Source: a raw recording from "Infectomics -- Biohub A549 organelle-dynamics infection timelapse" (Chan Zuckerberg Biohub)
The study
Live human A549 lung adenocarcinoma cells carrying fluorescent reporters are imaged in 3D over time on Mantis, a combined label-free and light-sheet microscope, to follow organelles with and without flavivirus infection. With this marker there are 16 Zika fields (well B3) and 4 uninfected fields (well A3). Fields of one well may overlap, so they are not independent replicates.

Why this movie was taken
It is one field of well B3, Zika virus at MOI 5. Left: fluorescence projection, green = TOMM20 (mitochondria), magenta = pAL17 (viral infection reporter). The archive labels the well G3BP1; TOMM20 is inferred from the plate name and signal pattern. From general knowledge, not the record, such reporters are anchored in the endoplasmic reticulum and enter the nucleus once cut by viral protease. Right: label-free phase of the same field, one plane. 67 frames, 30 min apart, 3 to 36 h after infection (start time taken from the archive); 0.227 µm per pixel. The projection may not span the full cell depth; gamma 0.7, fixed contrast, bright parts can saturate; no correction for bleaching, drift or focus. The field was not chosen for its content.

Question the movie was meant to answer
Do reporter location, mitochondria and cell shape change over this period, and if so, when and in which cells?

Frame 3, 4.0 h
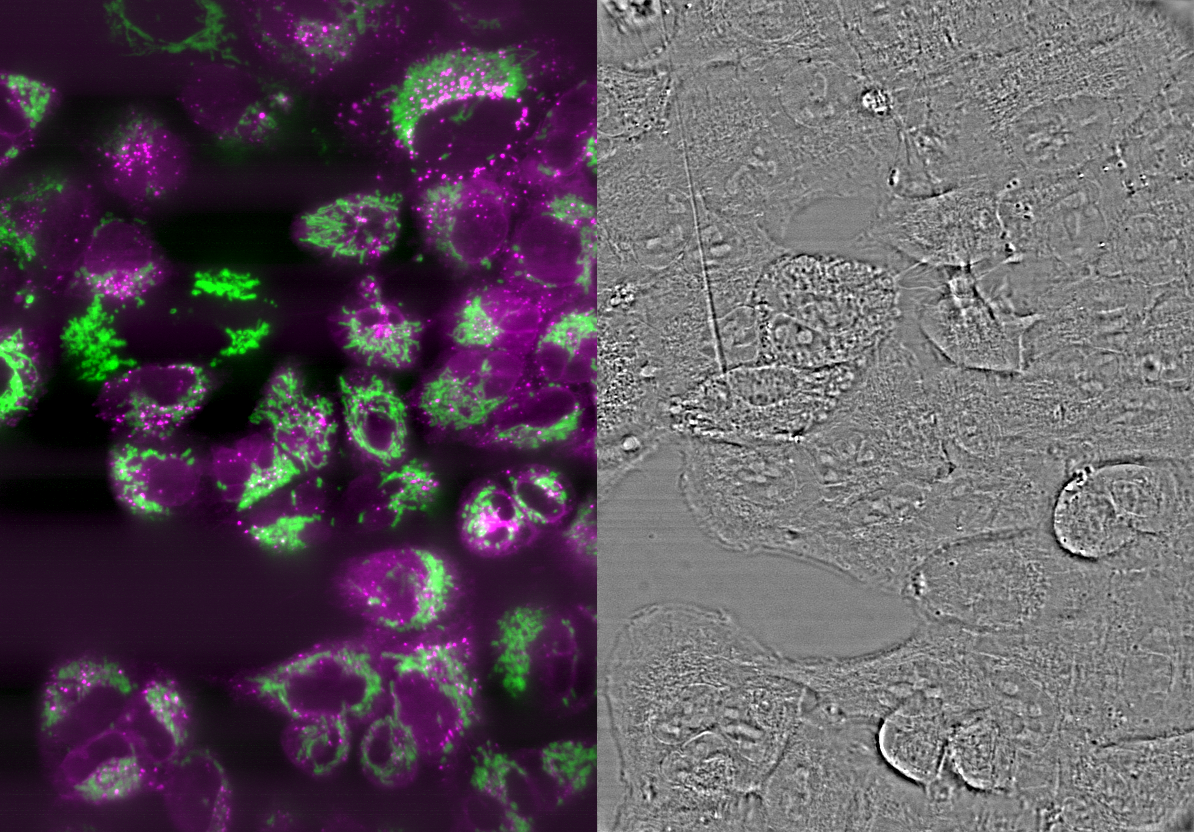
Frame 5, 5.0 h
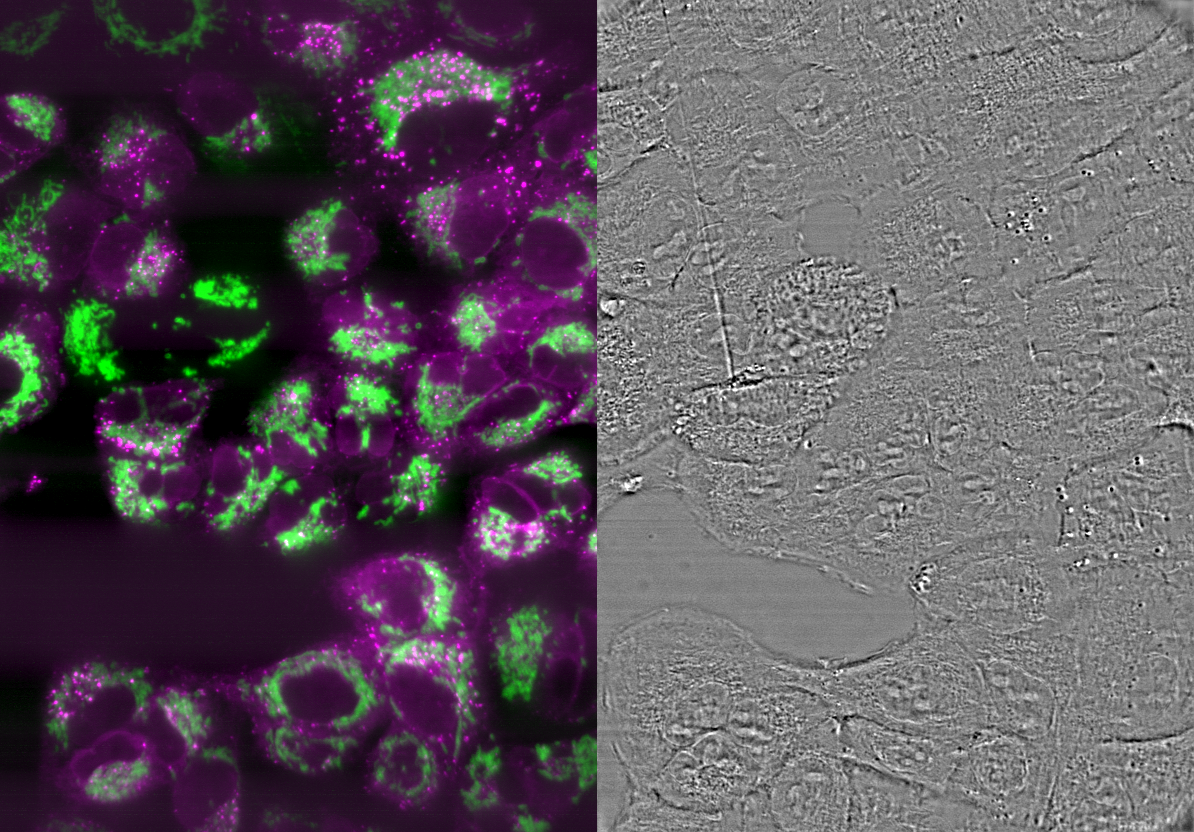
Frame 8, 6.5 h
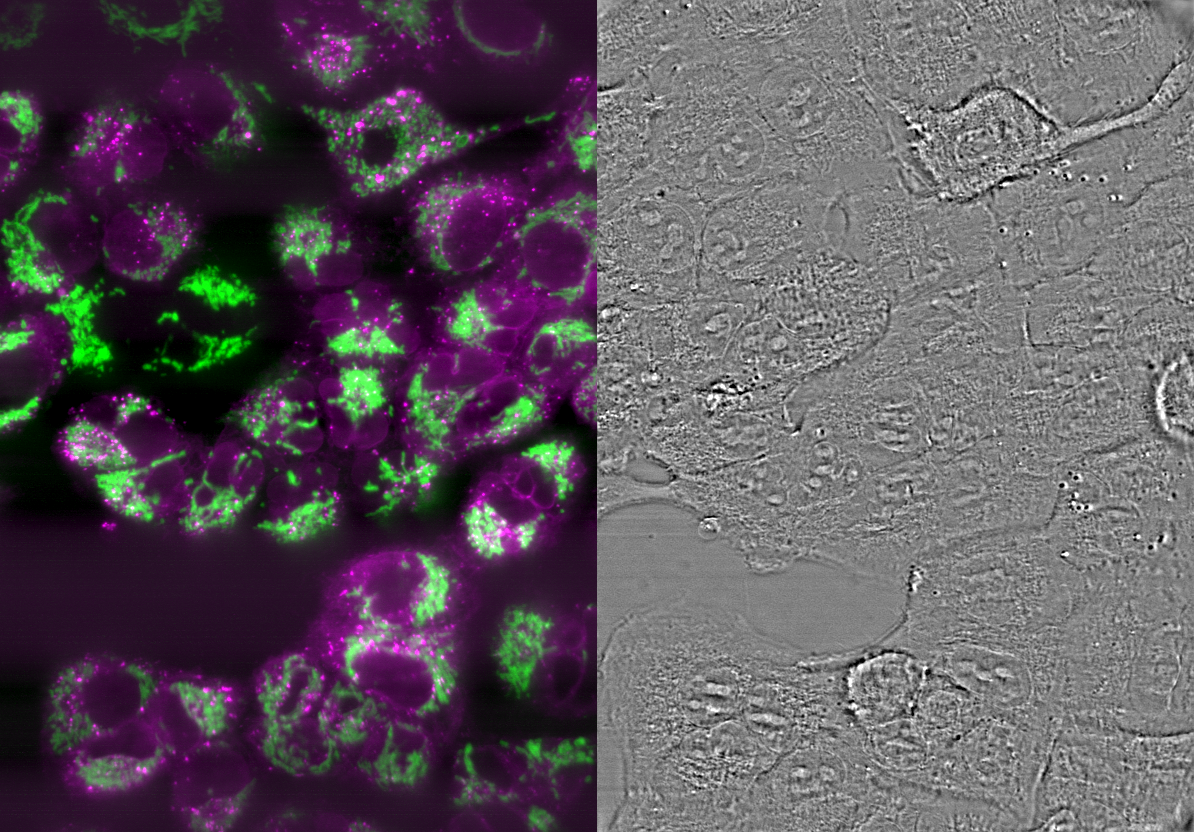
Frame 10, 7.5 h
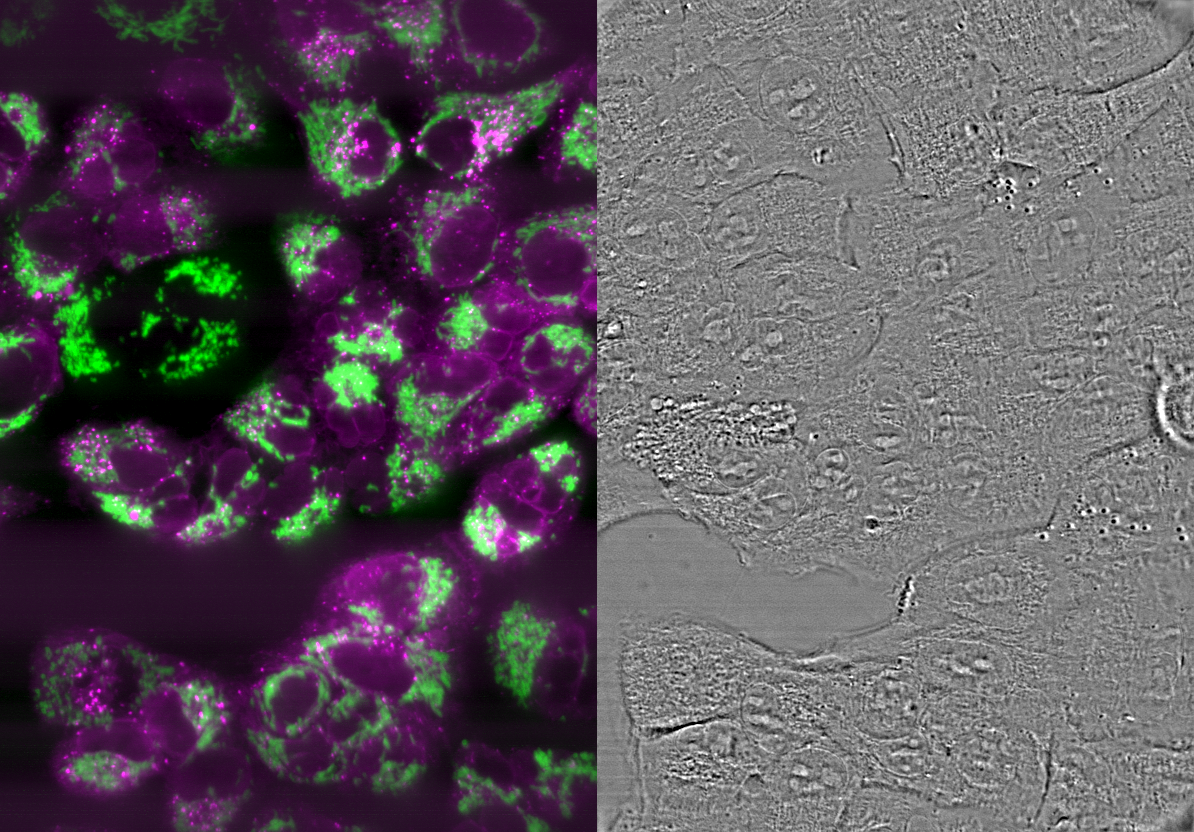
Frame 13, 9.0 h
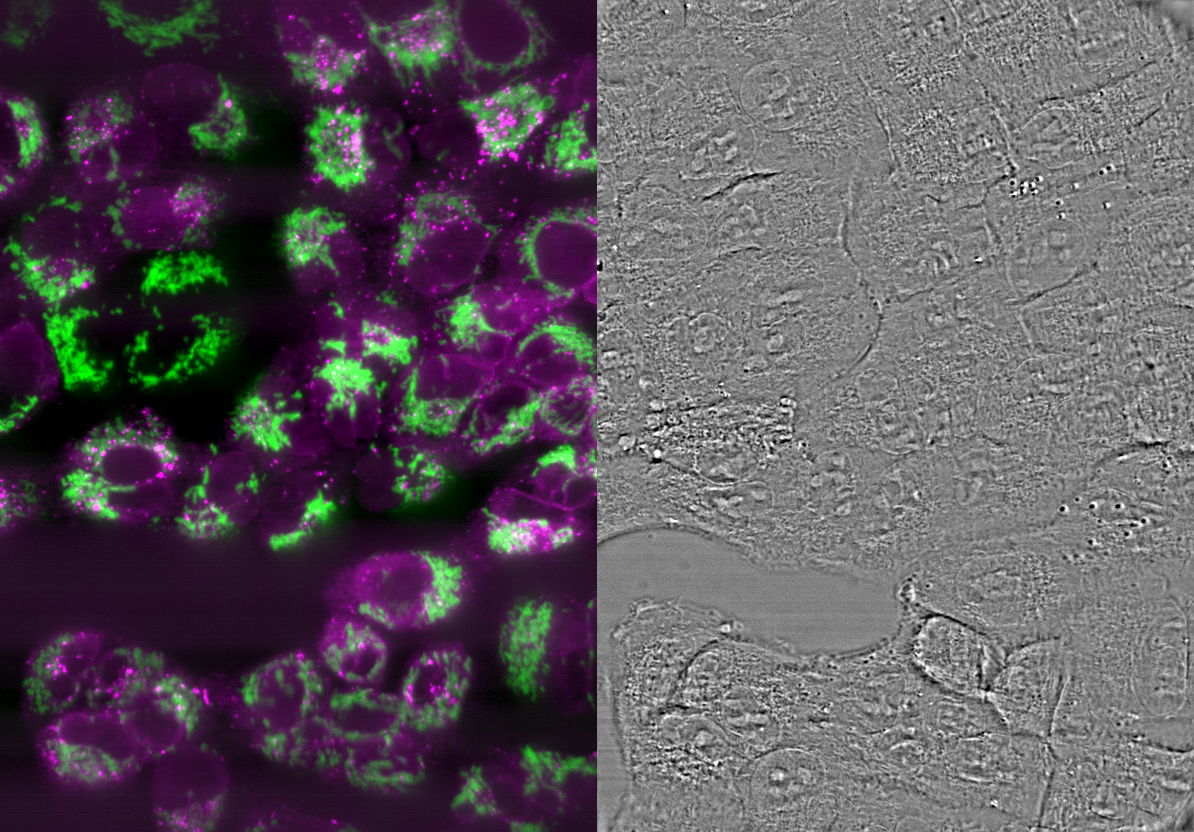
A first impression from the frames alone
Some late roundings last many hours while another late division stays fast. Seen: early mitoses usually finish within about an hour of rounding. A dark-nucleus cell is fully round from about 24 h and is a pair at 26 h. A reporter-poor cell stays spherical from 28.5 to 31 h before breaking into lobes. The upper-right cell is round or rough from about 24.5 h until it spreads at about 33 h, with a bar across it near 28.5 h and a compact pAL17-filled nucleus visible at 34 h. Yet a lower-right cell round at 33 h is a pair at 34 h, which argues against a uniform slowing of the field. Known: Zika virus has been reported to disturb centrosomes and mitosis in other cells. Inference: individual cells may be arrested or slip out of mitosis; if so, the upper-right nucleus could have gained reporter by mixing instead of cleavage.

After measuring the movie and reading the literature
Some cells in Zika-treated well divide unusually slowly
In the Zika-treated well 10 of 44 timed rounded cells took at least about 2.5 hours to start dividing, against 1 of 35 in two uninfected fields, but six of the ten come from the one movie that prompted the question, so a link to infection is not established.

Dividing A549 cells usually stay round for one or two half-hour frames before the furrow. The reader noticed late exceptions, and those cells are real. The dark-nucleus cell is fully round 24-25.5 h and a pair at 26 h; two reporter-poor neighbours stay round about 2.5-3 h before lobing; the upper-right edge cell is round from about 25 h and lobed by 29.5 h. A fifth, lower left, is round 23.5-25.5 h. Other late cells divide promptly.

The late pattern does not repeat. After 20.5 h, long roundings (5 detector frames or more) are 5 of 6 timed events in the main movie but 0 of 12 in the other infected fields and 1 of 17 uninfected. Early ones exist: a main-movie edge cell was round 5.5-8 h, and sister fields have long roundings beginning at about 15 and 18 h.

Counting all times, 10 of 44 timed events in the infected well and 1 of 35 in uninfected fields are long; medians are 2 and 1 frames. Six of the ten are in the movie that prompted the question. Without it the count is 4 of 29 against 1 of 35, p about 0.17; a cut of 4 frames gives 8 of 29 against 2 of 35, p about 0.03 (by hand). Field B_3_000003 has 0 of 9. This is one well against one, seeded unblinded, so a well-level excess is likelier than not but is not tied to the virus.

Most spheres end in two cells or lobes, which favours delayed mitosis over detachment. The clearest single case, in B_3_003003, shows a bar like a metaphase plate for four frames, a furrow, regression, an 11 h sphere, then blebbing. One cell in B_3_001000 with reporter already released spent about 2.5 h round, then divided unequally. No chromatin label is available, so mitotic state is untested. Blebbing leaves death open for the upper-right cell.

Mixing as the source of that cell's nuclear reporter is not supported: a filled nucleus sat at that edge at 19.5-24 h, before rounding, and the dark-nucleus cell's daughters stayed dark. The first point assumes the same cell, partly off the field.

Durations come from one phase plane, so projection did not produce them; the projection does lose rounded cells, making reporter readings during rounding unreliable.

Two of the long main-movie cells had dark nuclei and two lacked visible reporter, so their infection state is unknown. Field variation, light and lineage remain rivals.

No paper accompanies the data. The nearest result I opened, PMC5180086, reports aberrant mitoses in live Zika-infected neural progenitors; PMC5303270 reports spindle and centriole defects in fixed cells. What is left is possible lengthening in A549. Replicate wells, blinded scoring and a nuclear label are needed.

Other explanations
1) Field or well variation, or light or culture stress (about 45%). FOR: 6 of 10 long events in one field; B_3_000003 0/9; one well per condition; light is known to prolong mitosis (PMC10620154). AGAINST: uninfected movies share timing and layout and show 1/35.
2) Detachment or dying cells rather than mitosis (about 20% of long events). FOR: blebbing at the end of the upper-right cell and of the B_3_003003 cell; the left reporter-poor cell ends ragged; debris spheres persist for many frames in both wells. AGAINST: most long cells split and respread.
3) Clonal or ploidy trait (about 20%). FOR: the two reporter-poor, TOMM20-bright neighbours round nearly together; the regressed B_3_003003 cell also lacks visible reporter. Lineage not seen.
4) Upper-right nucleus gained reporter by mixing in mitosis, not cleavage (about 10%). AGAINST: a filled nucleus sat at that edge 19.5-24 h, before rounding (smoothed linearised pAL17 0.24-0.27; 0.14-0.18 for most of 26.5-34 h; 0.32-0.34 at 34.5-35 h); the dark-nucleus cell's daughters stay dark after long rounding. Limit: the cell was partly off the field, so identity is inferred.
5) Imaging or processing (under 10%). Durations come from a single phase plane, not the projection or an average, and no frames were duplicated at the tested level. Sampling adds about half an hour of error. A focus shift could change when a cell looks round, but not create furrows. The projection DOES lose rounded cells, so reporter readings during rounding are unreliable. Phase background also differs between movies and biases the detector; I used a common base.

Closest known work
NEAREST, opened by passages: PMC5180086, Zika in human neural progenitors, live imaging with H2B-mCherry: more aberrant mitoses (laggards, micronuclei, multipolar spindles, loss of progeny) than mock. Same: abnormal mitosis in Zika-exposed cultures, live. Differs: neural progenitors, chromatin label, no round-to-furrow duration in the passages read. Left as new: only a possible lengthening of rounding in some A549 cells, in one well, uncontrolled for well effects.
PMC5303270 (opened by passages): extra centriolar foci, multipolar and mispositioned spindles in HeLa, RPE-1, CHME-5 and ReN cells. Same: a mechanism that could delay mitosis. Differs: fixed cells, no A549, no timing.
PMC10620154 (opened by passages): light prolongs mitosis in RPE1 (about 20 to 29 min); a rival, with a smaller effect.
PMC9640912, PMC12336820 (not opened; abstracts): flavivirus protease reporters; no division timing in the text shown.
PMC7354628 (not opened): Zika protease targets nuclear pore proteins.
Five searches returned no paper measuring mitotic duration in Zika-infected A549; the search covers titles and abstracts of open papers only.

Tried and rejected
- The late-only form of the claim: rejected outside the main movie (0 of 12 late infected events).
- 'Most late roundings are arrests or slippage': rejected, since most end in two cells or lobes.
- Unseeded automatic tracking: swamped by debris and vacuolated cells in both wells.
- First detector with a frame-median threshold: background rises with time and hid visible uninfected roundings; replaced by a common base.
- First crops of two uninfected cells used wrong coordinates; redone in a check.
- Finding the cut-off upper-right cell in a neighbouring field: no overlap found, weak positive control.
- Close-ups of uninfected A_3_001000 and further infected sheets were blocked by the picture limit, so those events rest on reduced sheets plus the detector.
- Point reading of the dark-nucleus daughters' pAL17 fell in a cell-free gap at 26.5-27 h; the images in a check are the basis instead.

